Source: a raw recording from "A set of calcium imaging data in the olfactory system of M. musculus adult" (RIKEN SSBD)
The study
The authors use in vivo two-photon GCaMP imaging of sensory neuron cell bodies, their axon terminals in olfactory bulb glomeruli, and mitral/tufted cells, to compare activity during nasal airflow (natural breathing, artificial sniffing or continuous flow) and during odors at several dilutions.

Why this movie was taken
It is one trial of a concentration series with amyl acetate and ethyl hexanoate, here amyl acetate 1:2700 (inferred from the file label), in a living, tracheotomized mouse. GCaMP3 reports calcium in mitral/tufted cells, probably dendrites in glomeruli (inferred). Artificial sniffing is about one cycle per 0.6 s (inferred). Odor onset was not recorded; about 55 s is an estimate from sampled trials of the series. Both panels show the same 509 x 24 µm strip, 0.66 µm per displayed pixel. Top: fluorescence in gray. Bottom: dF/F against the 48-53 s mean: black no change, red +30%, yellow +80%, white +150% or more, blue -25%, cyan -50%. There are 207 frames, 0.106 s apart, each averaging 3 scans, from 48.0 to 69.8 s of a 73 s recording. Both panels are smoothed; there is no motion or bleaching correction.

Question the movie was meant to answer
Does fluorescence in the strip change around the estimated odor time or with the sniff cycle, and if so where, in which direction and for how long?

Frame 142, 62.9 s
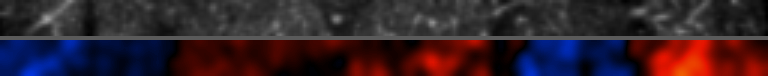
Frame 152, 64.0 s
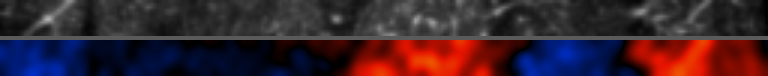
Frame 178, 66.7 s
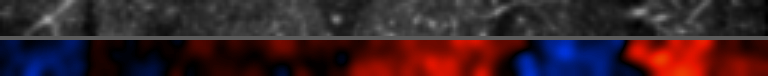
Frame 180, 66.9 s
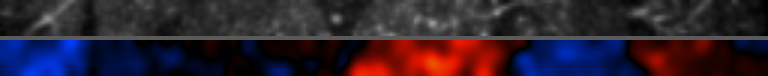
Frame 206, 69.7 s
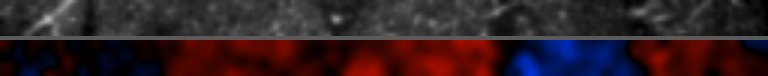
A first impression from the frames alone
The first and fastest-adapting glomerulus restarts on its own after the odor response, at a time that hardly depends on dose. The frames show far-end calcium fading to near baseline during the odor response and dipping below its mean at 61.7-62.0 s. It then jumps to about 30% at 62.9 s, peaks near 67% at 63.7 s, and pulses every sniff with declining peaks to the end. The notes report a restart at 62.7-63.0 s at all three acetate dilutions and no such series with hexanoate. A sensitive glomerulus recovering from adaptation while residual odor remains would be expected to restart later after stronger odor. A nearly fixed time instead suggests a delay set by the stimulus (valve or flow switch, odor desorbing from tubing or mucus) or by a circuit or receptor recovery clock. This is inference.

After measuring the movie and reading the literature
Faded smell signal restarts after odor apparently ends
In one mouse, in three of three amyl acetate trials, a smell-processing spot that had faded during about six seconds of odor began pulsing with each sniff again two or three sniffs after the odor apparently stopped, for a reason that these movies cannot settle.

What cannot be tested comes first. The movies carry no odor trace, use one apparent odor duration, and give one trial per dose in one mouse. The cause of the restart and its tie to odor offset, rather than onset, are therefore inferred.

The restart itself is seen in 3 of 3 amyl acetate movies and 0 of 2 ethyl hexanoate movies. At 1:2700 the far glomerulus responds strongly at 55 s, fades over six seconds, has no pulse between 61.2 and 62.4 s, and then pulses on each sniff with declining size. In all three movies every one of five column blocks restarts between 62.29 and 62.92 s. Loss of sniff pulses in the gap is clear by fit at 1:2700 and 1:8100 but not at 1:900.

Could processing have made it? Each frame averages three scans (0.106 s) and the panels are lightly blurred; neither can create a one-second gap or pulses at the sniff rate. Black-level subtraction inflates amplitudes about 2.5 times but not timing. Both panels come from the same data, so their agreement is not independent. Image shifts are small, and a neighbor moves the other way at 1:2700 and 1:8100. The excerpt omits 0-48 s, so earlier stimuli are unknown.

The reader's 'on its own' is weaker. All five movies have an abrupt event at 61.0-61.3 s, when acetate-driven glomeruli begin to collapse and suppressed ones jump. The restart follows by two or three sniffs. The near-fixed 63 s of the large pulses may reflect coarse sniff steps.

I favor washout of odor from a sensitive channel that strong odor had silenced (about 55%). Lingering activity at the strongest dose supports it, as does the middle glomerulus, whose second rise is later after stronger odor (half-rise 64.09, 63.87, 62.82 s). The far glomerulus speaks against the simple form: its half-rise is earlier after stronger odor (62.71, 62.92, 63.13 s) and its gap is shallower. Lingering bulb inhibition may contribute, since 24 of 24 extrapolations lie above the gap, though some by only 0.05. Yet other glomeruli, and this one with hexanoate, rebound without delay.

The nearest paper opened is PMC3578271, with duration-tested offset responses in interneurons. PMC7198493 offers a silencing mechanism, mainly in mutant neurons. What is left as new is the delayed sniff-locked series and the opposite dose trends of two glomeruli; the probable source paper could not be read and may already plot these traces.

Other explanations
1) Bulb inhibition outlasting the odor, then lifting while odor remains (about 25%, may coexist with washout). For: 24 of 24 exponential fits to the fading response predict a higher level at 61.6-62.1 s than seen; but the shortfall varies from -0.05 to -0.59 with the fit window and at the low end is near the noise. Against: the left glomeruli and, with hexanoate, this same patch rebound without delay, so generic release does not account for the wait.
2) Second odor or flow pulse near 62.7 s (about 10%). Cannot be excluded without a delivery record. Against: the right glomerulus, which responds at 1:8100, stays below baseline after 62.4 s at 1:2700 and 1:8100; sniff rhythm is continuous; nothing starts at 62.7 s with hexanoate.
3) Clock started at odor onset (about 7%). All opened trials share one apparent duration, so onset- and offset-locked timing cannot be separated. The restart differs by 0.6 s across doses on the first-pulse measure, but the first pulse of 2x baseline is at 62.3-62.9, 63.0 and 62.9-63.0 s, which is nearly fixed and fits a clock or coarse sniff steps.
4) Artefact of motion, focus, display, averaging or bleed-through (about 3%): see checks.

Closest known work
PMC3578271 (opened at passages), nearest: juxtaglomerular neurons with calcium responses locked to odor offset, shown with three durations of isoamyl acetate. Same: calcium rise after odor offset. Different: interneurons with an offset rise; no adapted, then delayed, sniff-locked second series in a mitral/tufted glomerulus in the passages read.
PMC7198493 (opened at passages): sensory neurons lacking OMP silenced by sustained depolarization, odor mixture including amyl acetate. Possible mechanism only; the normal-type cells in that study kept firing, which counts against a direct transfer.
PMC4585128 (opened at passages): reduced mitral/tufted glomerular response after 30 s odor; describes Lecoq et al. 2009 as finding peripheral, fast adaptation at high concentration. PMC6666444 (Lecoq) could not be opened.
PMC11908152 (opened at passages): mitral/tufted glomeruli with non-monotonic dose response across trials, stated not to be rapid adaptation; nothing found on washout.
PMC7335155 (opened at passages), PMC12236928 and PMC6597857 (opened, no match for the search words).
Left as new, if any: the delayed sniff-locked series and the opposite dose trends of two glomeruli.

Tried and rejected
Duplicated frames, saturation, drift. Flow stoppage: sniff pulses persist in the far-left region through the gap in 3 of 3 acetate movies (amplitude 0.25, 0.21, 0.19).
Claims narrowed after the recheck: 'fixed time at all doses' depends on the threshold; 'complete loss of sniff pulses' is clear in 2 of 3 by fit; 'gap deeper than predicted' is sensitive to the fit window; 'restart unlike any other glomerulus' is wrong, the middle one has a slower second rise; 'hexanoate shows nothing' is wrong, the patch bursts at once in 2 of 2. The earlier wording that the mouse was of an anesthetized type is withdrawn; the record says only living and tracheotomized.
Dose follows file number (25, 26, 27), so dose and trial order cannot be separated. Columns near 760 have very low baseline and were not used for amplitude.

